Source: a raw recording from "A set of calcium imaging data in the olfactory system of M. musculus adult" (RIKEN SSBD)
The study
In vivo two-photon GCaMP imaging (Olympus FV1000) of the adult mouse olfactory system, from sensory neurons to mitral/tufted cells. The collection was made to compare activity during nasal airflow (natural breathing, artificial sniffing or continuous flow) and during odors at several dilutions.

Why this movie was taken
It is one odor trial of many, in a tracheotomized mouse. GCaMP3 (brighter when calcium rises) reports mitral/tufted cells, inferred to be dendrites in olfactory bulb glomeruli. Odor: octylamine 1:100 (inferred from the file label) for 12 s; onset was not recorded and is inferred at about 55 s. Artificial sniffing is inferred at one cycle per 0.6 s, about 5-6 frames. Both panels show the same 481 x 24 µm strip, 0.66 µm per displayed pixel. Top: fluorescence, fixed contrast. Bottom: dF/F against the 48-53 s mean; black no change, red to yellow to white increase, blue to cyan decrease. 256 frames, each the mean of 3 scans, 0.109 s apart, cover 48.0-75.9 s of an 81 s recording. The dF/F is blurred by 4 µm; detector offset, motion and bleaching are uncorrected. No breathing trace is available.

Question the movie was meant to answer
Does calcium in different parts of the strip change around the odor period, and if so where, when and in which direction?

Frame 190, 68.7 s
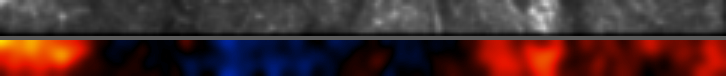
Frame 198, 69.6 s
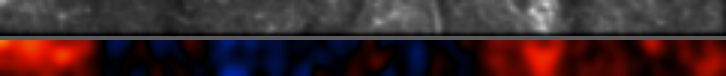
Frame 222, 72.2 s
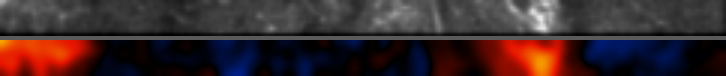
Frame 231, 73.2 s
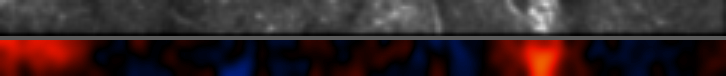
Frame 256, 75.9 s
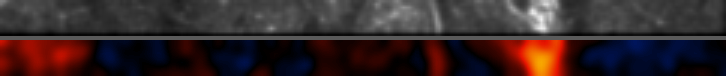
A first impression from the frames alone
Compact patch gains calcium again after the odor while every other excited group is level, fading or below baseline. Frames: the patch is only moderately raised at 68.4-69.6 s, clearly higher at 70.3 s, and by 72.2-75.9 s is as strong as early in the odor. Raw fluorescence is also bright. Meanwhile the outer neighbor weakens and the tufts beyond the gap sit below baseline. The notes add that it pulses little and jumps at 74.0 s. Thinning residual octylamine predicts a fall, not regrowth. Inference: self-sustained dendritic or external tufted cell firing, release from inhibition by the now silent neighbor across the gap, relief from odor-driven presynaptic inhibition, or an off-type receptor response. Focus change is the main alternative, because this bright patch borders dark tissue.

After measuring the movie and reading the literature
Dendrite patch dips, then brightens after odor ends
In one field of a mouse's smell centre, a small patch of nerve-cell branches dipped as an odor ended and then partly brightened again while the other odor-excited areas faded; this held to the end of the recording in three of four trials and was brief in the fourth, and a focus change is not ruled out.

The decisive controls do not exist here: no calcium-independent channel, no z control, no blank trial, nothing after 75.9 s. What follows is one structure in one field, seen in four octylamine trials.

Odor excites several groups of mitral/tufted dendrites. At offset, near 67.5 s, the strongest group, across the dark gap, returns to baseline within about two seconds. The compact patch falls from about 0.75 to 0.40 dF/F and regrows to 0.56 by 74-76 s, about 70% of its odor peak and from a raised plateau.

In 4 of 4 trials the patch is higher at 72.2-76 s than in its dip, by more than any silent strip, while outer, shoulder and tufts fall. The claim narrows to 3 of 4 for persistence to the end: trial 11 peaks at 72.4 s, then drops to background drift, and barely clears the silent strips overall (0.096 against 0.087).

The gain traces an oblique process and bright foot; in all four trials the process brightens as its flank darkens. Lateral registration does not remove it, the gap does not brighten, and clipping would only reduce it. The movie averages three scans, is smoothed and has a fixed contrast and an unsubtracted offset; these can change amplitudes and hide fast spikes but would not make one structure rise beside a falling flank. The excerpt does cut the end of the rise.

Focus is the main rival. An arc and a spot not excited by odor brighten over the same seconds in 4 of 4. With silent areas they account for 27, 81, 79 and 95% of the patch's later variance. Against focus, silent-strip texture hardly differs between dip and late (0.971-0.980, ceiling 0.978-0.982), though it did change from baseline to dip (0.921-0.945), so part of the plateau may be a plane change. Detrended patch-arc correlation is low in three trials but 0.59 in trial 15. A real calcium rise remains more likely than not, about 60%.

Cause is untested. Tufts are quiet by 68.6-69.3 s, but half-rise comes at 71.1-72.2 s, which speaks against an immediate release by that neighbour. Slow lifting of suppression, intrinsic persistence and receptor recovery all remain. Cell class and number are inferred; trial 15 does not support a single unit.

The source paper could not be read. The nearest opened work, PMC13066794, shows seconds-long post-odor dendritic activity in mice. Left as new is only dip and regrowth in one ON-responsive structure, and unread papers by title may cover it.

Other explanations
1. Focus shift or hemodynamic tissue motion, about 28%. For: arc and spot brighten on the same slow schedule in 4/4; R2 of patch on arc, spot and silent areas 0.27, 0.81, 0.79, 0.95 (three slow regressors, so high R2 is expected of any shared trend); about 1 px drift from about 58 s, with y partly relaxing after odor in three trials; texture returns towards baseline late (0.941-0.969); trial 15 sharpness rises 0.96 to 1.04. Against: dip-to-late texture near its noise ceiling, process up with flank down, steps unmatched by rigid shift, detrended patch-arc r -0.10, 0.17, -0.09, 0.59, and inconsistent pre-odor patch-on-arc slopes (0.60, -0.16, 0.14, -0.04).
The next three are possible causes of a real rise, so probabilities overlap.
2. Release by the silenced tufts across the gap, about 12%. Against: tufts are below 5% of peak at 68.6-69.3 s, half-rise is at 71.1-72.2 s, 2.3-3.5 s later. Slow or wider release remains possible.
3. Residual odor or recovery from adaptation in receptor neurons, about 15%. For: outer and shoulder remain sniff-locked after odor. Against: they fall while the patch rises.
4. Pure OFF response, below 10%: patch is strongly ON and stays above baseline.
5. Scatter, lateral drift, clipping or scaling, below 5% for the rise. Scatter can deepen the drop at offset.
6. Spontaneous fluctuation, about 7%: serious for trial 11 (0.090 before odor), less for the other three.

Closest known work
NEAREST OPENED: PMC13066794 (post-odor dynamics in mice and locusts, 2026). Same: calcium in mouse mitral/tufted glomerular dendrites, activity for seconds after odor, including rebound after suppression. Differs: whole glomeruli and largely exclusive ON and OFF ensembles; here one ON-responsive structure dips and partly regrows. That temporal shape in one structure is all that is left as new.
Also opened, in passages: PMC8059884, glutamate on mitral/tufted dendrites with prolonged return after offset; PMC3578271, OFF juxtaglomerular cells, another cell class; PMC6397952, mitral/tufted spikes signalling concentration decrements; PMC4254087, long mitral bursts and cited bistability; PMC12044044, slice excitation outlasting stimulus by about 1.5 s; PMC3610170, offset responses from sniff bursts in awake mice.
Not read: PMC3761593 (Patterson 2013, odor afterimage; not in the open collection) and Matsumoto 2009, 'Odor-induced persistent discharge of mitral cells in the mouse olfactory bulb' (cited). By title the latter may already report this; unchecked.

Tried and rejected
Lateral motion: gain unchanged by registration (an earlier attempt, a check, failed on an argument). Scatter: gap falls or is level. Clipping: absent at dip, at most 0.34% late. Immediate release by tufts: 2.3-3.5 s delay. One cell from seed correlation: fails in trial 15, and most of the excited field co-fluctuates before odor. Two sources for drop and regrowth: patterns overlap. Patch alone in rising: arc and spot also rise. Removing focus with arc, spot and silent regressors: inconclusive, since they absorb 27-95% of variance and pre-odor slopes are inconsistent. 4/4 persistence to the end: fails in trial 11.

